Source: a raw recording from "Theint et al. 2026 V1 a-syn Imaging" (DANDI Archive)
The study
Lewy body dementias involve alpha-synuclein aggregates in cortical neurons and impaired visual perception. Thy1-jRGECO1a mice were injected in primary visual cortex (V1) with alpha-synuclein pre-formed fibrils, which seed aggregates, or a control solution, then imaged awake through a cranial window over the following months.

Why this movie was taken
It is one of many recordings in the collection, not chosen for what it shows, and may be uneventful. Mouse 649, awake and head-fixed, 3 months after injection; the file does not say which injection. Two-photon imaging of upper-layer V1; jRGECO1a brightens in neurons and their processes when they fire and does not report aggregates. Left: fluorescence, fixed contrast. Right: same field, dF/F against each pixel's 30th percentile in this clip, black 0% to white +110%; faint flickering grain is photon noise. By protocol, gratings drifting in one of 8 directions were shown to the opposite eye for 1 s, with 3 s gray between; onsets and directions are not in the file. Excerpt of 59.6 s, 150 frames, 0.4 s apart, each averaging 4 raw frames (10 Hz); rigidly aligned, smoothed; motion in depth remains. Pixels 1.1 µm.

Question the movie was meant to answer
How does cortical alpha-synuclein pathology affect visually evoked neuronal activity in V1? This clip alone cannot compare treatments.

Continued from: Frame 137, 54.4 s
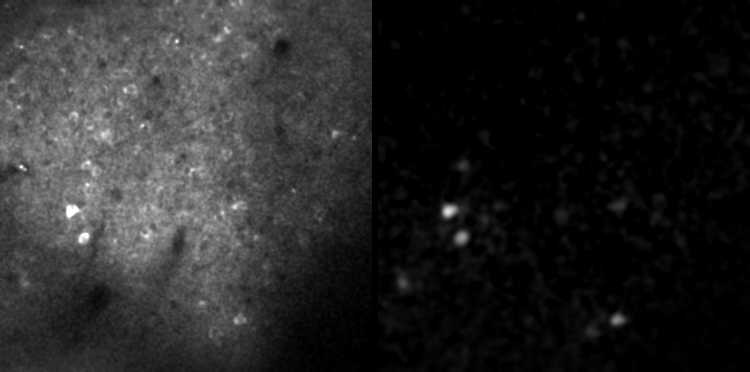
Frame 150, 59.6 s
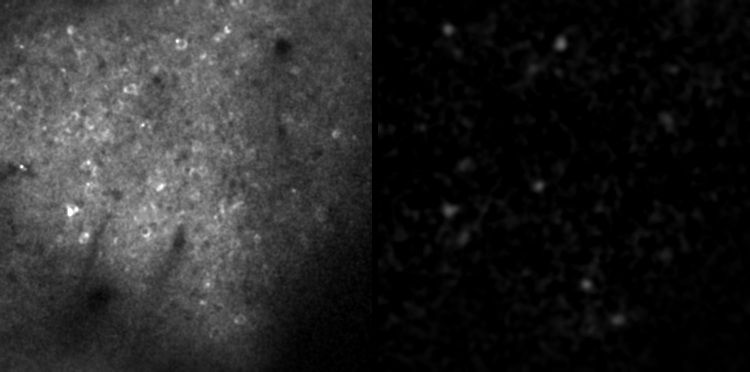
V1 fires a strong late burst after the neuropil has faded, rests, and then goes through one more shared response. At 54.8 s both left-pair cells climb further, the upper to the top of the dF/F range, and the elongated right soma, a bottom soma, a central soma and a left-edge cell fire with them, while neuropil stays near 3%. This comes about 1.2 s after the shared rise began, so it could be an offset response or recurrent re-firing of the core ensemble. All are fading at 55.2 s and nearly at rest by 55.6 s. At 56.0 s the adjacent upper-left pair that fired at 4.4 s becomes active on its own.

The upper left soma and the third soma above it fire from 57.2 s, slightly ahead of a weak neuropil rise at 57.6 to 58.4 s, about 4 s after the one at 53.6 s and so further supporting visual drive. The lower left soma and the central soma peak last, at 58.4 s. At 58.0 s the elongated fifth profile of the 1.2 s burst brightens again, with a streak that may be its dendrite. The lift is strongest in the lower tissue, whereas a faint one at 56.8 s was in the upper, so input may reach patches unequally. The response has largely cleared by 58.8 s, leaving scattered weak somata. This rhythm alone reveals nothing about synuclein's effect.

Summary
Excitatory V1 neurons fire, calcium enters, jRGECO1a brightens, and extrusion restores the baseline. Here, brief shared rises in neuropil recruited sparse somata against near silence. Across the field these rises recur every 4.0 s, peaking near 1.2, 5.6, 9.6, 14.4, 17.6, 21.6, 25.6, 29.6, 33.6, 38.4, 41.6, 45.6, 49.6, 53.6 and 58.4 s. This matches the stimulus period, and black-screen recordings of this mouse at other ages lack the rhythm, so they are probably grating responses. They are far larger in labelled tissue than in vessel shadows, so stray stimulus light does not explain them.

A few neurons dominated. The left pair joined most shared rises. The elongated right-side profile fired repeatedly until about 26 s, was quiet until 38 s, then fired at 38 to 44 s and near 54.8 s. Between shared rises, other neurons fired singly or in small groups, as at 4.4, 22.4 and 48.0 s. Resting outlines kept their contrast throughout, so large depth shifts are unlikely; small ones remain possible for the faintest cells.

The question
The movie does not answer it. At 3 months, this V1 still produces brief population responses at the stimulus rhythm, carried by sparse, overlapping neurons whose calcium recovers. That is a partial description of visually evoked activity in one mouse, inferred from timing because onsets and directions are missing. Nothing links it to alpha-synuclein: the injection is unidentified, the sensor does not report aggregates, and there is no baseline or control. Neither the sparse firing nor the repeatedly active cells can be called pathological. Elsewhere, fibril-seeded mice showed stronger cortical responses during whisking [PMC8643497], but that was somatosensory cortex nine months after striatal seeding. An answer needs stimulus-aligned responses and tuning compared across many fibril- and control-injected mice, with aggregate burden measured.

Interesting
First, the elongated profile and the lower left soma, far apart, fire together again after a shared rise has faded (3.2, 16.0, 19.6, 43.2 and 54.8 s), often with a bottom soma. Their activity outside shared rises correlates at about 0.7, against at most 0.2 when one trace is shifted by whole stimulus cycles. This could be an offset response or reactivation of a coupled ensemble; in mouse V1 the same ensembles appear in evoked and spontaneous activity [PMC8376248]. Confidence is moderate for the co-firing, low for its cause. Test it with known onsets and varied grating durations.

Second, the elongated profile falls nearly silent from about 26 to 38 s while the neuropil rhythm and the left pair continue. Direction tuning, adaptation or arousal could explain this; stable resting outlines argue against focus loss. Confidence is moderate; repeated randomised directions with pupil and running measurements would separate these causes.

Third, the neuropil response weakens over the minute, from 23% in the first cycle and mostly 9 to 16% through 41.6 s to 5 to 9% in the last four, while resting brightness stays steady. Adaptation, lower arousal or the order of directions could explain it. Confidence is moderate for the decline, low for its cause. Test it with longer recordings and repeated directions.

